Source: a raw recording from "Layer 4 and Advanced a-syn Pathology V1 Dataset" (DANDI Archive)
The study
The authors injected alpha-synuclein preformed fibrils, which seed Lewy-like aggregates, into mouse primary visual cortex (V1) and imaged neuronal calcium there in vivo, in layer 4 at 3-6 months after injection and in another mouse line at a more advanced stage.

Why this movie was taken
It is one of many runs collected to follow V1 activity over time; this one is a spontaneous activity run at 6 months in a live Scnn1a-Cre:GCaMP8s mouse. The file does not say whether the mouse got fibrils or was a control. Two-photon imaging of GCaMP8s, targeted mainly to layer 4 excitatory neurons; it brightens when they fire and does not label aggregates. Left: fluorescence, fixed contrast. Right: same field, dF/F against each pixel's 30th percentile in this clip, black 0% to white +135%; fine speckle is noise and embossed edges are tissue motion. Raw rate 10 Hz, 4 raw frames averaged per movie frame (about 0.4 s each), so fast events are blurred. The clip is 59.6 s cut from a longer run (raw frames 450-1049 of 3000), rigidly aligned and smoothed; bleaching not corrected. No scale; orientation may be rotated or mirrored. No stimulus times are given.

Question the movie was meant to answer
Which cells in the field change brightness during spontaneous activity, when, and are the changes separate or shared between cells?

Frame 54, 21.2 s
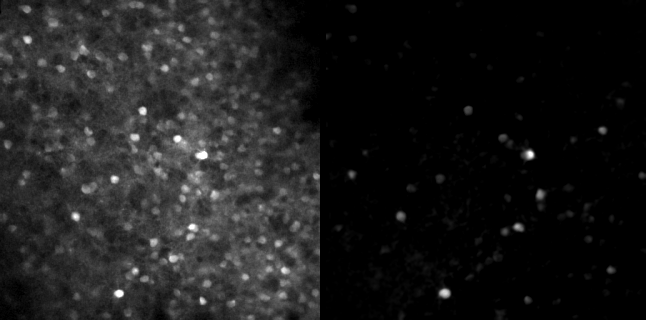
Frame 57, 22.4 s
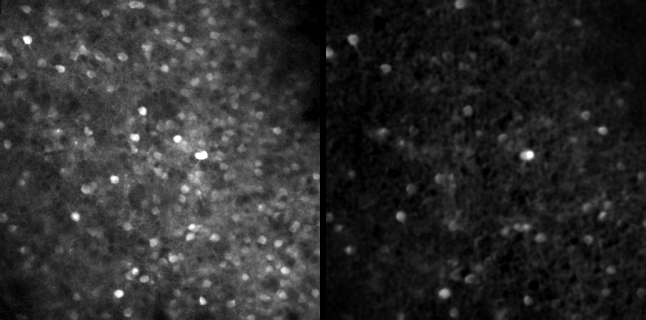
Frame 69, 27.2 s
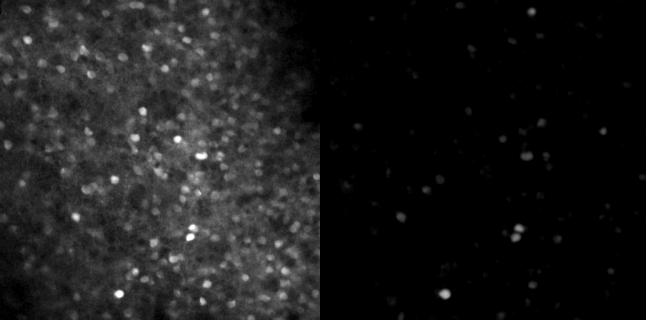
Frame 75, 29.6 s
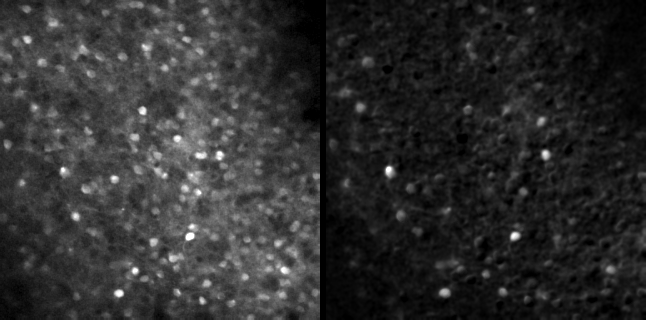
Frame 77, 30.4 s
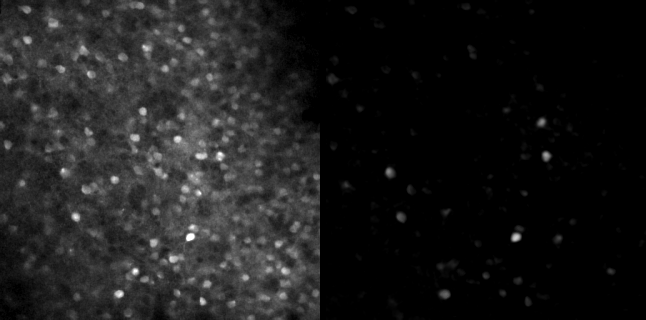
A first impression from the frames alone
A similar set of five scattered neurons stands alone in two haze lows about 22 s apart. Seen: at 21.2 s and again at 43.6 s, when the neuropil haze is nearly absent, somata at what look like the same five positions remain above baseline. The intervening low at 30.4 s looks different: the right-of-centre cells and the other lower-central cell dominate, with only faint signal in the bottom and lower-right cells. Known: cortical ensembles can reappear during spontaneous activity. Inference: this could be reactivation of a recurrently connected group, with the lows exposing cells that do not depend on the shared drive. It was picked out afterwards, and frequently active cells could overlap by chance. Relative strengths also differ between the two times.

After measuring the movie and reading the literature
Same five bright cells at two quiet moments
Five scattered mouse visual-cortex neurons are bright at two dim moments 22 seconds apart, but each stays active for many seconds, other cells are bright too, and one minute of film cannot separate a true recurring group from chance overlap of slowly active cells.

The deciding test could not be run: define the group on one part of the full recording and look for it in the rest. Where the same mouse's earlier movie shows three of the five positions, those cells were almost silent and uncorrelated.

Seen. At 21.2 and 43.6 s the diffuse neuropil signal is low, and five somata at the same positions are bright at both. Of 378 segmented cells, these five and no others exceed 0.25 dF/F at both times after neuropil subtraction; the number is 8 at a threshold of 0.15 and 4 at 0.40. The 30.4 s low has different leading cells.

The still frames hid how the neurons behave between lows. All five are up together in 20 of 150 frames, in two long epochs spanning haze highs as well as lows. They do not stand alone: 15 and 11 cells are active at the two times, and four of the five are up at three other lows. The dark, neuropil-free look comes partly from the display baseline.

Is one group returning? Against time-shifted traces, the chosen pair passes at the strict threshold (4 shared of 8 and 6, p about 0.01) but not at 0.25 (p 0.29). Once the shared quiet start is removed, p becomes 0.16 and 0.82. Correcting for 111 possible pairs of lows, nothing is significant, but that test missed every implanted group of up to 12 cells, so it says little. Outside the two epochs and after frame 66 the five are uncorrelated (-0.004).

Several results point the other way. The pair ranks first of 111 at strict thresholds. The five stay modestly correlated after the quiet start when the second epoch is kept (0.23, p 0.009). Three cells rise together at both onsets (post hoc p 0.002), although shifted data often match that (p 0.88). All rest on cells chosen for being active together. Focus change looks unlikely.

Untested: cause, wiring, common drive, any link to alpha-synuclein; the record gives no treatment. The nearest paper opened, PMC8376248, already reports ensembles in spontaneous activity of mouse visual cortex, in layer 2/3; a layer 4 example is not established here, so nothing new remains.

I commit, at about 68%, to post hoc overlap of slow, frequently active cells; a small recurring subgroup remains possible at about 25%.

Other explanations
1. A genuine recurring co-active subgroup (core: central pair, lower-central upper, bottom), about 25%. For: three of these cells rise together at both onsets, near frames 51 and 103 (3 of 9 and 6 risers, post hoc p 0.002); central and lower-central r 0.77, 97th percentile of active pairs; the correlations above. Against: shifted data give a best onset pair of 3 cells just as often (p 0.88); no correlation of the five outside the selected epochs after frame 66. Recurrent wiring is untested; common drive such as running or arousal was not recorded here.
2. Focus or sideways motion, about 5%. For: background structure early is slightly less like the late mean (0.92-0.93 against 0.96). Against: shift small; somata keep their outline and position while brightness changes, and some unnamed neighbours change differently; early-on and late-on cells are balanced, 35 and 28 of 378. No z record, so not excluded.
3. Display, averaging or saturation, about 2%. The 30th-percentile baseline, fixed scale and four-frame averaging cannot choose which cells are bright, and left-panel traces reproduce the set. They do set how many cells look lit at a low, because haze is not subtracted on the right; this produces the 'stand alone' look.

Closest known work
PMC8376248 (opened passages), the nearest: ensembles in spontaneous activity of awake mouse visual cortex, two-photon, tested against shuffles. Same idea; differs in layer 2/3, GCaMP6, full sessions across days, no haze lows. Nothing established here is new beyond it. PMC8643497 (opened passages): fibril-seeded mice, somatosensory layer 2/3, more spontaneous activity, higher pairwise correlation during whisking but no group difference when stationary; used circular shifts. Differs in area, layer and seeding site. PMC6262979 (abstract only): reliable assembly detection in calcium imaging is a challenging problem.

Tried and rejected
Not runnable, and needed to decide: the full 3000-frame run with a set defined on one part and tested on the rest; a visually driven run of the same field; running or pupil traces; mouse treatment. Rate-only null that ignores slow traces (p 0.013 at 0.25, 0.003 at 0.40): rejected as deciding test because plateaus break its independence. Population vectors: 54-110 r about 0.13; target block 0.106 against null -0.10 (post hoc p <0.0025), but p 0.997 when any block position is allowed; without the five r is 0.10 and the block 0.087, so any similarity is not mainly theirs. Whole-clip correlation of the five, 0.57-0.585 (p <0.001), and 0.52 with both epochs cut (p 0.002): include the shared quiet start.

